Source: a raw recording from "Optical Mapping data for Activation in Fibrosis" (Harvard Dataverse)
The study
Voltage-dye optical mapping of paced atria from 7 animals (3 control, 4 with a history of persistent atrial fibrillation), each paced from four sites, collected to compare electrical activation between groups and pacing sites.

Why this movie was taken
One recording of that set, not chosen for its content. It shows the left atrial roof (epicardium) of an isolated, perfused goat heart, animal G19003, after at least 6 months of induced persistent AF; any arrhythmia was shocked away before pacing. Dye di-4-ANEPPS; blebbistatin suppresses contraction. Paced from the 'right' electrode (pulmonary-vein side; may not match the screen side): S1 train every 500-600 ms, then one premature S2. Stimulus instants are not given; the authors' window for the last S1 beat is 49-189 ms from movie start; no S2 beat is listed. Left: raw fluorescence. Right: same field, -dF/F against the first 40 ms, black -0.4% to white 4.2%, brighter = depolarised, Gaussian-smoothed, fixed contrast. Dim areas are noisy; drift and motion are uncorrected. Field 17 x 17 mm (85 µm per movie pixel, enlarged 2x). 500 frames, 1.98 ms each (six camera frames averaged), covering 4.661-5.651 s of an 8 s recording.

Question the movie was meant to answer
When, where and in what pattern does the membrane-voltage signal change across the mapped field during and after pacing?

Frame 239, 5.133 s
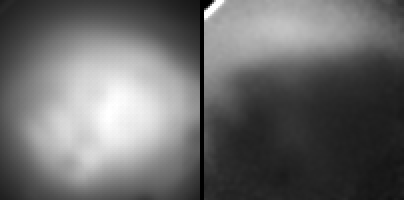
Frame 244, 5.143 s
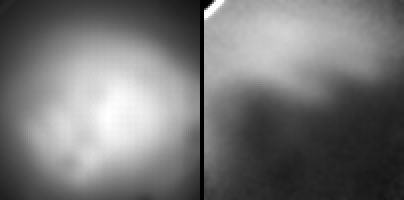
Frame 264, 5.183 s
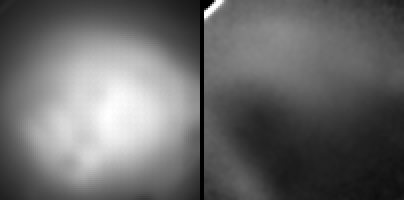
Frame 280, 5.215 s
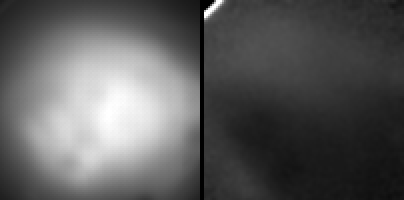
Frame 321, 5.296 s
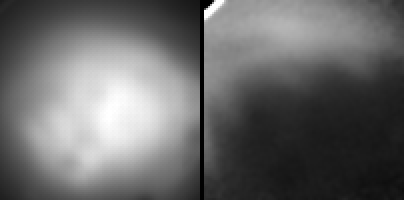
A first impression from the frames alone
A central column flares on alternate cycles and can lead the entering surface front. Frames: a local rise appears in the column from about 5.077 s (clear at 5.113 s) and again from 5.374 s (visible at 5.395 s). It is barely present for the fourth wave and absent before the sixth. The flares lie about 300 ms apart, two tachycardia cycles, and each begins about when the edge first depolarises or slightly before, with quiet tissue between. A tail in about the same column is visible on S1 (4.802 s). Inference: a deep or poorly coupled bundle may follow 2:1 while the epicardial surface follows 1:1, supplied by another route than the visible front. Established: such dissociation between atrial layers is described in AF, and slow recovery or weak coupling gives 2:1 conduction.

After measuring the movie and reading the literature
Separate atrial patch flares on alternate fast waves
During a fast atrial rhythm in one goat heart with long-standing fibrillation, a small patch well ahead of the advancing surface wave lit up by itself three times, about two waves apart, and only faintly on the two waves in between, as if it were fed by another route.

Three checks that would decide this cannot be made here: mapping from the inner surface, a ratiometric motion control, and the rest of the 8 s recording. One that was made, the timing against the entering wave, gave a mixed answer.

After the last paced beat this heart entered a fast rhythm. Each wave came in from the top and stopped about halfway down, with cycles of 161 to 142 ms. The source paper describes what is probably this recording, calls it the likely start of AF and excludes it.

In the poorly responding lower half one patch depolarises by itself, with quiet tissue between it and the front. It is large in 3 of 3 alternate cycles (0.39, 0.29 and at least 0.24%) and small in the 2 between (0.11, 0.10%); the large flares are 291 and 257 ms apart. A blind search of the lower field finds this one site, about 2.4 mm2. The first reader missed the third large flare, which strengthens the pattern; the faint intermediate events, no larger than artefact in another animal, weaken 'absent'.

Processing is unlikely to be the cause. Averaging six camera frames and smoothing over one pixel cannot create alternation, and the flares have the same size in the raw panel and survive shift regression. Nor do they follow light from the front. The 1 s excerpt does limit the count to five cycles, so a lasting 2:1 rhythm is unproven.

Whether the patch leads depends on the method. Relative-rise and tangent onsets put it 4 to 8 ms ahead of the edge in the first two large flares; a fixed threshold puts it 4 to 10 ms behind. Only the last flare clearly starts first, with 6 of 7 edge blocks still not rising when the movie ends.

The best reading is a poorly coupled patch reached by another route and responding strongly on about every second wave. Depth is inference. The direction of spread differs among the flares, against one fixed bundle, and alternans of a patch driven on every cycle remains a serious rival. Some surface sites alternate with it and others do not.

None of the five other movies repeats it. G19004 has isolated sites firing less often than its top edge, but not 2:1; four have no sustained rhythm.

Block between atrial layers, including Wenckebach block and transient epicardial 2:1 block, is already shown in human left atrium (PMC13098657). This is at most a new optical example of a known kind, in one animal.

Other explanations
1. Amplitude alternans of a patch activated on every cycle. For: faint intermediate events; some surface sites partly alternate (y 60, x 70: 0.45, 0.73, 0.25, 0.49, 0.30%). Against: faint events lie at the artefact floor; other surface sites do not alternate in step (y 80, x 15: 1.63, 1.41, 1.36, 1.01, 1.29%). About 25-30%; not separable from 2:1 with five cycles.
2. Light scattered from the entering front. For: flanks rise 0.11% with the first flare. Against: no scaling with the top-region signal and a gap of quiet tissue. Under 5% for the large flares; may explain the faint ones.
3. Motion or focus. For: column lies on a raw gradient of 1.6% per pixel; brightness gradients explain 5, 37 and 22% of the three large patterns; fitted apparent shifts reach 0.4 px, though contaminated by voltage. Against: flares persist after shift regression. About 8%, since no ratiometry exists.
4. Same layer as the front, fed from outside the field by a dim in-plane route. Not excluded, about 30%; compatible with separate activation but not with depth.
5. Slow tail of the previous wave. Against: fresh rise after troughs at 404 and 703 ms.

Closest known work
Nearest opened: PMC13098657 (in part, by keyword). Human left atrial posterior wall with electrodes on both surfaces: blocked beats, Wenckebach and sustained block between layers, transient 2:1 block on the epicardium. Same kind of event; differs in species, two-layer proof and no optical signal. Left as new: only an optical example in a goat, of a localised patch responding strongly on alternate waves; depth unproven.
PMC8496790 (opened): same experiment; notes the arrhythmia and excludes it.
PMC7047215 (opened in part): human mapping and model of fibrosis-driven layer dissociation; cites Eckstein 2011 for dissociation in goat AF (not opened). No alternate-cycle patch in the passages read.
PMC4568403 and PMC4668124: two-sided optical mapping of human and sheep atria; could not be opened.
PMC4164003 (opened in part): optical signals average subsurface tissue. Shows deep activity could be seen, not that it is here.
PMC4400155 (opened in part): rabbit ventricle, probing depth about 2 mm with another dye.

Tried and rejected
The lead: dropped as a firm claim after the fixed-threshold test reversed its sign. One consistent direction of spread: rejected. The earlier claim that surface waves alternate in step: narrowed, as left-hand sites do not. A half-rate spectral peak was not sought because only five cycles exist. Global shift fits follow the voltage signal and are not clean motion estimates. Scripts that stopped part way were replaced or rerun. Searches found no match to an alternate-cycle patch in optical mapping; they cover open titles and abstracts only.

